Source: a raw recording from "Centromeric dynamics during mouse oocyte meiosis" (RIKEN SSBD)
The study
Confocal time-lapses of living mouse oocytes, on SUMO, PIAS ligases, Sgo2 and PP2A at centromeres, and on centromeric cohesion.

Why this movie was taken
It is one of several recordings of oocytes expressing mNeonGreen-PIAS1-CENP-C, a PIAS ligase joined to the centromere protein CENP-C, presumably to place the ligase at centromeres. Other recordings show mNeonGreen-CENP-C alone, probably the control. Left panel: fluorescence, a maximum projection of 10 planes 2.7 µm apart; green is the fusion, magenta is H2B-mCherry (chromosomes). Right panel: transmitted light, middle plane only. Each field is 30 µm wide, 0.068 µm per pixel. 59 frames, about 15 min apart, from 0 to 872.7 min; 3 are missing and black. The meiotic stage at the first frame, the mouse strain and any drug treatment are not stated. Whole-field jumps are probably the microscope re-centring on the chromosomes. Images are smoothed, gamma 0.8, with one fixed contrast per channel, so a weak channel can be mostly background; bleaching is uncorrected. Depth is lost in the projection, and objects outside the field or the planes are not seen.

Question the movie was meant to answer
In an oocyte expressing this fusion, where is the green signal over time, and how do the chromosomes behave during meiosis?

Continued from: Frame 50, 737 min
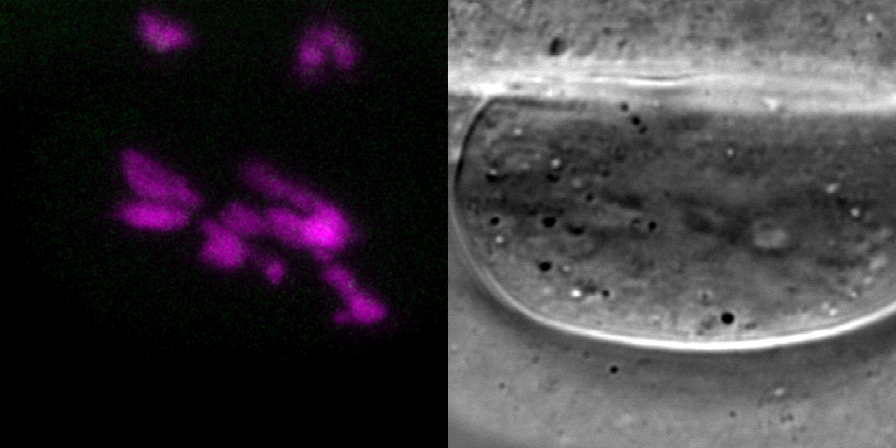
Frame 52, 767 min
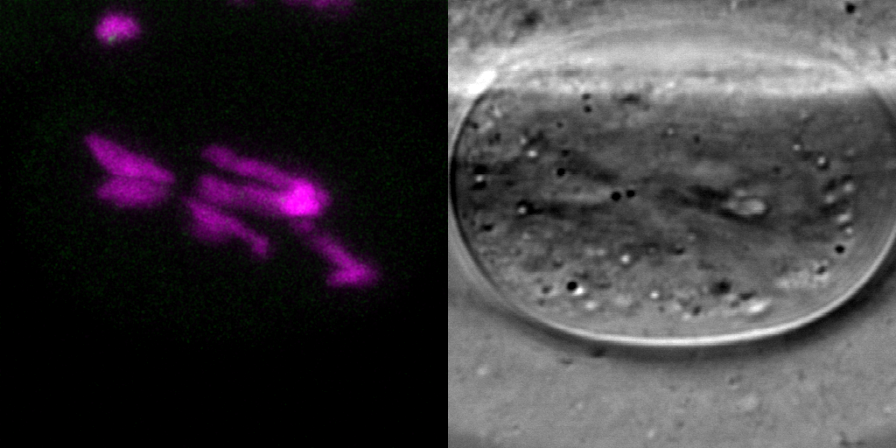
The polar body's chromosomes draw out into parallel strands without dividing, mainly between 752 and 767 min. Three strands converge on the brightest H2B mass or lie beside it. The longest reach about 8 µm, probably several chromosomes end to end or chromatin stretched along leftover microtubules, although turning or a shifted imaging depth could also expose their length. The small central body I called more clearly separate at 737 min now joins a neighbouring strand. No matched sets or rebuilt nucleus form, and the refractile oval still coincides with the brightest mass, suggesting compact chromatin or an attached vesicle. A few faint fusion foci recur at the same places on these chromosomes from 737 to 752 min, so a trace of fusion remains.

The polar body's outline, still smooth, now spans almost the whole field, about 29 µm, still within the ordinary range for a first polar body.

In the oocyte, the smaller chromosome retains weak fusion signal. The arch-shaped one has nearly left the field, farther from its neighbour than before, so either the oocyte turned or its chromosomes are still moving apart; pairing cannot be reassessed.

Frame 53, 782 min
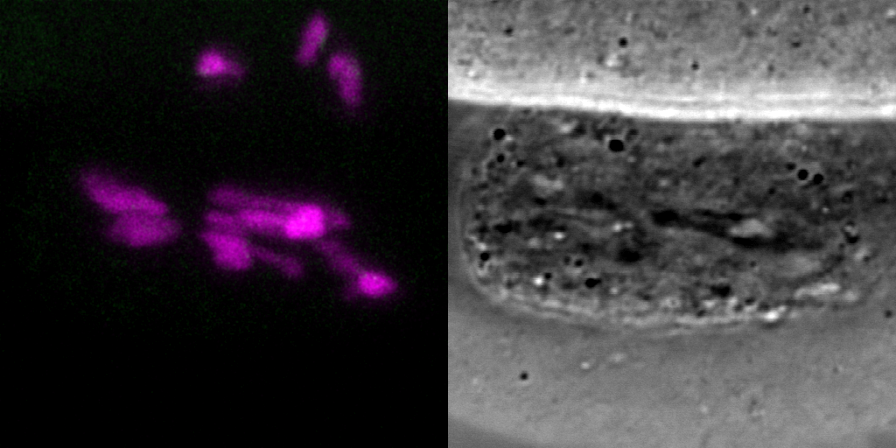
The polar body abruptly degenerates while the oocyte beside it keeps its normal appearance. Within 15 min its smooth outline turns irregular, its depth below the oocyte's edge falls from about 16 to 14 µm, its cytoplasm becomes darker and coarser, and its diffuse haze in the fusion channel drops by about half. The oocyte loses neither its haze nor its fine texture, so a focal shift alone is unlikely; a leaky membrane has probably let soluble protein escape. Polar bodies are cells designed for apoptosis (PMC3179692), but nothing here reports how this one dies. Its condensed strands persist undivided, with at most faint fusion foci; the distal bar rounds up, perhaps by turning.

The oocyte's arch-shaped chromosome may have come apart into single sister chromatids. It had nearly left the field at 767 min; two separate rods, each about 3.5 to 4 µm long, now lie in roughly that place with a gap near 1 µm. If they are its two lobes, centromeric cohesion has probably been lost without an organised anaphase II. Two chromosomes that had merely touched, or a newly arrived one, would look similar, and weak fusion signal on both rods does not show which ends are centromeric. The smaller chromosome, if it is the same one, moved about 6 µm relative to the polar body and now lies about 7 to 9 µm from the rods, so the widening I suggested at 767 min did not continue. No plate forms here.

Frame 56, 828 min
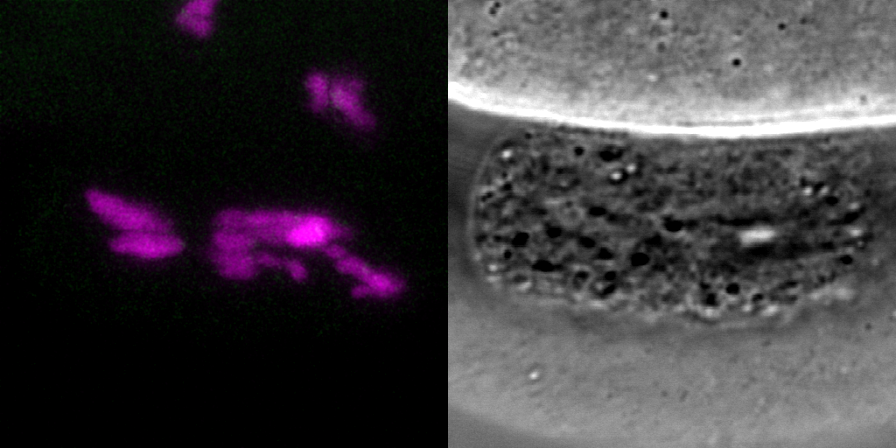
The oocyte's two rods draw together instead of moving apart, so they show no poleward separation. Their centres close from about 3.5 to 2 µm by 813 min, and the bodies now almost touch along their sides, one of them looking forked. This weakens my 782 min idea of sisters coming apart: they may still be linked, be neighbouring chromosomes, or overlap in depth. Their weak fusion signal forms no sharp focus that would locate the centromeres. The rods move about 3 µm toward the polar body, mostly by 797 min, while the smaller, weakly fusion-positive chromosome moves a similar distance the other way. Rotation of the oocyte could explain part of this, but their spacing also grows from about 7.5 to 10.5 µm, so spindle forces may contribute. Still no plate forms here.

The polar body's cytoplasm grows coarser still and its outline stays irregular, so its degeneration is lasting rather than a flicker of focus. Its chromosomes alternate between two appearances, most clearly a compact distal bead and a beaded string, probably because imaging depth shifts; allowing for that, they now hardly rearrange. The rounding I noted at 782 min was therefore probably not remodelling. They remain condensed and undivided, with a few faint, recurring fusion foci.

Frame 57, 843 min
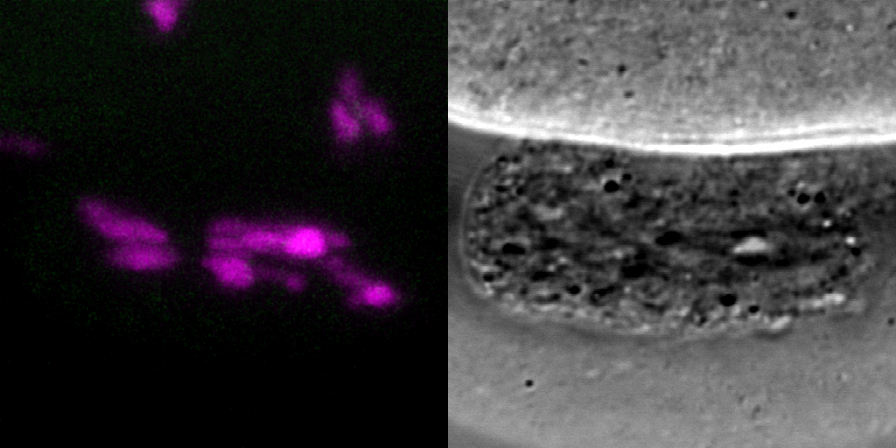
The oocyte's two rods now sit in a three-lobed cluster, which leaves their pairing undecided. Two bright lobes form an inverted V about 4 µm across, meeting on the side away from the polar body, much like the arch at 737 min, as telocentric sisters with surviving centromeric cohesion would. But a fainter third lobe stands at the apex, where a single dyad should show only two arms. It could be part of the joined pair at another depth, or a further chromatid or chromosome. The weak fusion signal near the cluster's middle marks no clear focus, so touching chromosomes remain possible.

The oocyte's chromosomes keep dispersing. The pair and the smaller chromosome each shift about 2 µm in opposite directions relative to the polar body, widening their spacing from about 11 to nearly 15 µm. A faint third body enters at the field edge near the cell boundary; it is probably another oocyte chromosome at a different depth. Spindle forces or oocyte rotation could contribute, but no plate forms here.

The polar body still looks degenerate, and its chromosomes stay condensed and undivided, with only faint fusion foci. Their distal bead returns, continuing the alternation I attributed to imaging depth.

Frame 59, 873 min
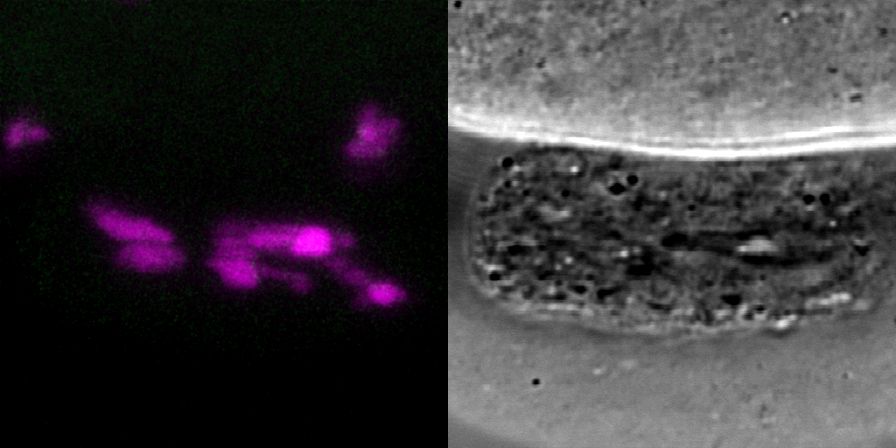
The oocyte's paired chromosomes change shape while staying connected, which is compatible with a turning dyad but does not prove one. By 858 min they form a V with two arms and a bright junction on one side, swung by roughly 90° from the arrangement at 843 min, and the third lobe seen then is no longer distinct, so it may have been part of the same body at another depth. By 873 min the V closes into a lobed clump about 4 µm across. Two independent chromosomes would be less likely to turn together, although tilting in depth could mimic this. The weak fusion signal is most evident near the clump's middle, but still too diffuse to place the centromeres.

The smaller chromosome leaves the field by 873 min, while the third body sharpens into a compact, lobed chromosome, probably by rising into the imaged planes. The oocyte's visible chromosomes therefore end the recording dispersed, about six hours after division, with no plate here. Whether the unseen majority aligned, and whether the fusion causes this scatter, needs a full view and the control.

The polar body still looks degenerate; its chromosomes remain condensed and undivided, with only a few faint fusion foci.

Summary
Meiosis I separates homologous chromosomes: microtubules pull on centromeres while cohesin holds each bivalent together, until separase cuts arm cohesin. At 0 min this oocyte is in prophase I, its nucleus intact. The nucleus breaks down and chromatin condenses by 15 to 45 min, and bivalents become compact rods by 90 min. From about 196 min they stretch while slowly gathering, the group shortening along their shared axis from about 24 to 13 µm, into a loose metaphase band at 376 to 391 min. At 421 min the bivalents come apart untidily, and by 436 min one compact set faces inward with centromeres leading, indicating anaphase I. By 512 min a polar body of ordinary size contains the other set. The oocyte's chromosomes scatter from 497 min and, where visible, stay dispersed to 873 min. Some look like dyads, so centromeric cohesion probably survives in at least part of the complement. The polar body's chromosomes stay condensed and rearrange without dividing until that cell degenerates at about 782 min. The spindle, cohesin and SUMO are unlabelled, so their roles are inferred.

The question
The movie answers this partly. Fusion location is clear through meiosis I: it is concentrated in shared centromeric foci plus weaker chromatin signal at 0 min, and at bivalent ends from 75 to 391 min. It is on the leading side of the oocyte's set at 436 min. In meiosis II it persists more weakly in the oocyte (527 to 873 min), with only a few faint foci on polar body chromosomes. Bivalents biorient, align incompletely and enter anaphase I. Equal segregation, metaphase II alignment and sister cohesion remain unresolved here, because most oocyte chromosomes leave the field. Few cells are compared, so an effect of the fusion is suggested, not shown.

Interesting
1. The oocyte's chromosomes scatter about 75 min after homologues part. Two other oocytes with this fusion do the same within about 90 min, and one of them later regathers most chromosomes into a group. In three oocytes with CENP-C alone they stay in one group and form a plate. Centromeric PIAS1 may disturb the passage into meiosis II. Confidence is moderate, since cells are few and some control frames are missing; test with more oocytes, a ligase-dead fusion and chromosome spreads.

2. Fusion is much weaker on polar body chromosomes than in the oocyte from the time they are first seen, despite bright H2B, although faint foci recur in the same places from 602 to 873 min. Another fusion oocyte shows the same contrast, whereas one CENP-C-only oocyte keeps similar foci in both sets for about four hours. Loss may therefore be specific to the fusion. Confidence is moderate because depth differs; test with matched-depth imaging and staining of endogenous CENP-C.

3. The polar body degenerates abruptly between 767 and 782 min: its outline roughens and shrinks, its cytoplasm coarsens, and its diffuse fusion-channel signal halves, while the oocyte looks unchanged. Confidence is fairly high that it is dying, but not how; test with membrane-integrity and caspase reporters.

